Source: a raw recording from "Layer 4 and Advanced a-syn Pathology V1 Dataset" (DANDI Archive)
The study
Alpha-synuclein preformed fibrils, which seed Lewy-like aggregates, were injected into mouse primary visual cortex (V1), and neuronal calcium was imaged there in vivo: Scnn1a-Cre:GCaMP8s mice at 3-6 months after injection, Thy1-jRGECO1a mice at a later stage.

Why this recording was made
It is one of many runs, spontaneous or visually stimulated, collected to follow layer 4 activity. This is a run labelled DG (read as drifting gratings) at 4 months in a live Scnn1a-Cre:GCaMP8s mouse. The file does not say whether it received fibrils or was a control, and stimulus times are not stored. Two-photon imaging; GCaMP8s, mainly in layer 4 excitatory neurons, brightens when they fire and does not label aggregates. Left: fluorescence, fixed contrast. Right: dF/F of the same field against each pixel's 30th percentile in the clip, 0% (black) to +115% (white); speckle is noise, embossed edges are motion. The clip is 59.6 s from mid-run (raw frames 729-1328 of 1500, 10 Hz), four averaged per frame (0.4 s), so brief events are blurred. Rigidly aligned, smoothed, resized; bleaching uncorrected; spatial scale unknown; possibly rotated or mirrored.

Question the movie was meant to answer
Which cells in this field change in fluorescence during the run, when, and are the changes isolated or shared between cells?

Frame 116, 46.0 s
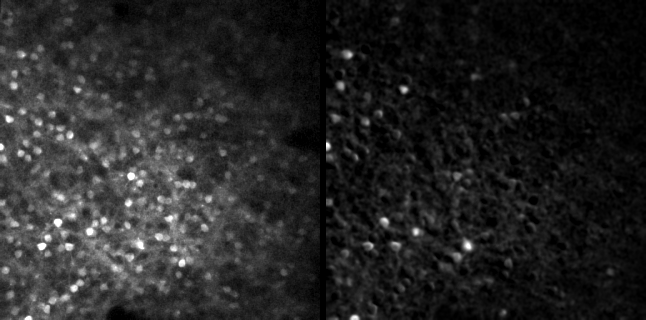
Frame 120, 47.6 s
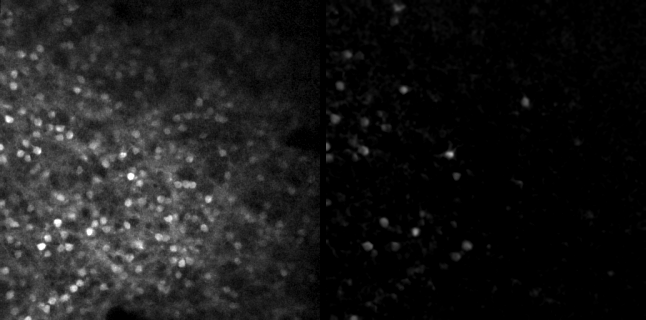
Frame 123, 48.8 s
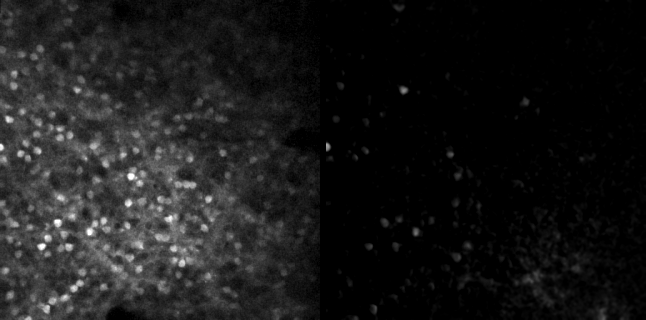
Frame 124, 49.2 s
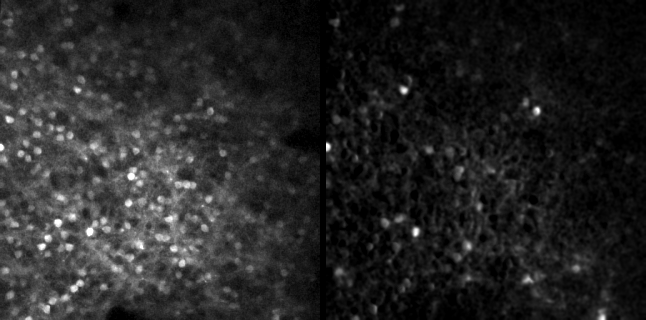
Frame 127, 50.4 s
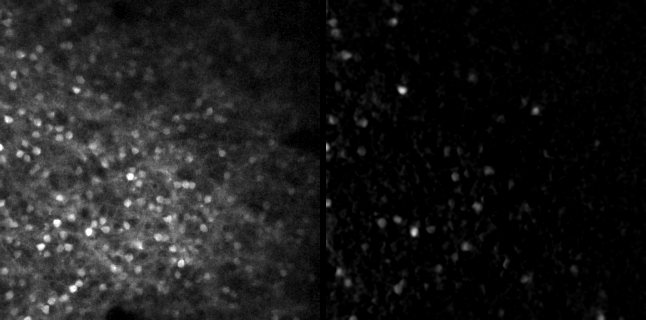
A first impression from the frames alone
Two widely separated layer 4 somata switch on together and then rise and fall together for about 14 s. Seen: both cells switch on at about 44.0 s and are strong at 45.6 s. Both are weaker by 48.8 s, strong again at 49.2-50.4 s, dim at 52.4 s, raised at 54.4 s and raised again at 57.6-58.0 s. The match is imperfect, because at 56.0 s the dense-side cell is bright and the distant one is faint. The notes mention these moments but never join them into one pair. Many silent cells lie between them, so optical bleed-through is unlikely. Inference: shared tuning, a common thalamic input or membership of a distributed ensemble. One pair picked by eye from hundreds may be chance.

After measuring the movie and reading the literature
Two distant visual neurons brighten and dim together
Two nerve cells far apart in a mouse's visual cortex switch on in the same 0.4 s frame and share four bursts over about 15 s, in a field where 307 of 403 cells follow a 4 s rhythm that is probably the moving-stripe stimulus, so this one pair is most likely an ordinary case of similarly driven cells, although the stimulus times needed to prove that are missing.

First, what could not be tested: stimulus times are missing, no other opened movie contains both cells, and only 600 of 1500 raw frames are here. This is one pair in one episode.

The observation holds. Two somata 142 px apart in a 320-px field go from 0.01 and 0.15 dF/F to 0.46 and 0.44 in one 0.4 s frame at 44.0 s, fall by 48 s, rise at 49.2 s and pulse twice more. Three of four peaks coincide; the last differs by 1.2 s. Both are compact, with 20 quiet somata between, so bleed and motion do not explain it. Processing could distort details: four-frame averaging hides lags under 0.4 s, the zero-clipped dF/F panel inflates some correlations, display clipping flattens A, and the excerpt leaves about four cycles. It cannot create the pair, because A's unsaturated rim shows the same pulses.

The likeliest cause is ordinary. In this field 307 of 403 cells carry an unusual 4-s component; in the equally processed spontaneous run, 10 of 351 do. Other grating runs give 259 of 299, 181 of 243, 123 of 242 and, weakly, 36 of 265. I infer that it is the grating cycle. Part may be diffuse neuropil, since dim and bright pixels change by the same 5%. The two cells peak near the field's phase, and 4.0 s is the best of seven periods for both.

That account is incomplete. Removing the 4-s component lowers the episode correlation only from 0.77 to 0.62. Removing mean and trend leaves 0.58 (p=0.031 uncorrected); three population components leave 0.30-0.38, within reach of shifts. A's last pulse is off the rhythm. Co-tuned cells would share an on-period as well as pulses, which fits the remainder, but so would a common internal drive.

Chance selection also remains. The pair is in the top two of 77,815 over the clip at 0.87, just above the 95% max-over-pairs null of 0.85, and below it in the active-cell test, 0.85 against 0.88. Before 44 s the relation is weak (0.31, or 0.15 without the first 20 frames) and A ignores B's event at 2.4 s. Matched distant pairs exceed the shifted mean in six of six movies, including the spontaneous one, so such pairs are common and need no grating.

The nearest opened paper, PMC4040453, found preferred direction in mouse V1 independent of distance between cells. What is left as new is a single unreplicated layer 4 example. The record does not describe it and no source paper was found. Shared tuning is plausible but untested; a fibril effect cannot be judged.

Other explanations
1. Chance selection of one pair by eye (about 18%). For: full-clip 0.87 is only just above the 95% max-over-pairs null of 0.85; 0.85 is below 0.88 in the active-cell test; the pre-episode relation is weak. Against: same-frame onset, zero lag, 3 of 4 coincident peaks.
2. Internal ensemble, brain state or common thalamic input beyond the stimulus (about 14%). For: r=0.62 survives 4-s removal and 0.58 survives mean and trend removal; matched far pairs also occur in the spontaneous run (122 vs 50). Against: 0.30-0.38 after three components; A ignores B's 2.4-s event. No behaviour record.
3. Motion, focus, brightness or screen light (about 2%). For: the whole field dims at 48 s, and the 4-s change is about equal in dim and bright pixels (5.2% and 4.6%), so part of the field rhythm may be diffuse neuropil or brightness. Against: A and B change by about 100% in compact somata.
4. Optical bleed or one cell's process (under 1%): no bridge between them.
5. Fibril pathology: cannot be judged; treatment unrecorded, aggregates unlabelled.

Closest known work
Nearest: PMC4040453 (passages opened): mouse V1, drifting gratings, calcium imaging; preferred-direction difference and signal correlation do not depend on distance, noise correlation does. Same: far-apart cells sharing tuning is expected. Differs: known stimuli, no fibrils. Left as new here: only one unreplicated layer 4 example.
PMC4974656 (passages opened): tuning similarity falls with a length constant near 40 um over otherwise diverse preferences. Differs: joint orientation/spatial-frequency tuning, known scale.
PMC8376248 (passages opened): ensembles in layer 2/3, spontaneous and grating-evoked, identified with circular-shift statistics. Differs: layer, repeated sessions.
PMC8643497 (passages opened): fibril-seeded mice, S1 layer 2/3; pairwise correlation raised during whisking, not at rest. Differs: area, layer, striatal injection.
PMC6971207 (passages opened): layer 4 Scnn1a-Cre cells imaged with phase-reversing gratings; no pairwise episode in the passages read.
PMC5078743 (abstract only): intermingled orientation preference, weak clustering.

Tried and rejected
- Left-panel trace of A inside the episode: display-saturated; replaced by right panel and unsaturated rim.
- Pre-episode partial correlation of 0.62-0.77: an artefact of fitting the regression over the whole clip to a zero-clipped trace; refitted it was 0.31 or 0.15.
- My first wording that the shared rises are 'largely' the field rhythm: narrowed, since r stays 0.62 after 4-s removal.
- Exceptional field-wide onset at 44 s: 8 somata step by >0.25, 86th percentile of start times.
- Exceptional duration: 3 other cells last longer (44, 53, 78 frames vs 40 and 38).
- 4-s rhythm as a codec or four-frame averaging artefact: peak phase in decoded frames differs by movie (5.5, 1.1, 8.3, 6.4, 4.4 of 10) and the equally processed spontaneous run has it in 10 of 351 cells.
- Repeating stimulus order: no recurrence up to 52 s.
- Pair in other runs: no field contains both cells.

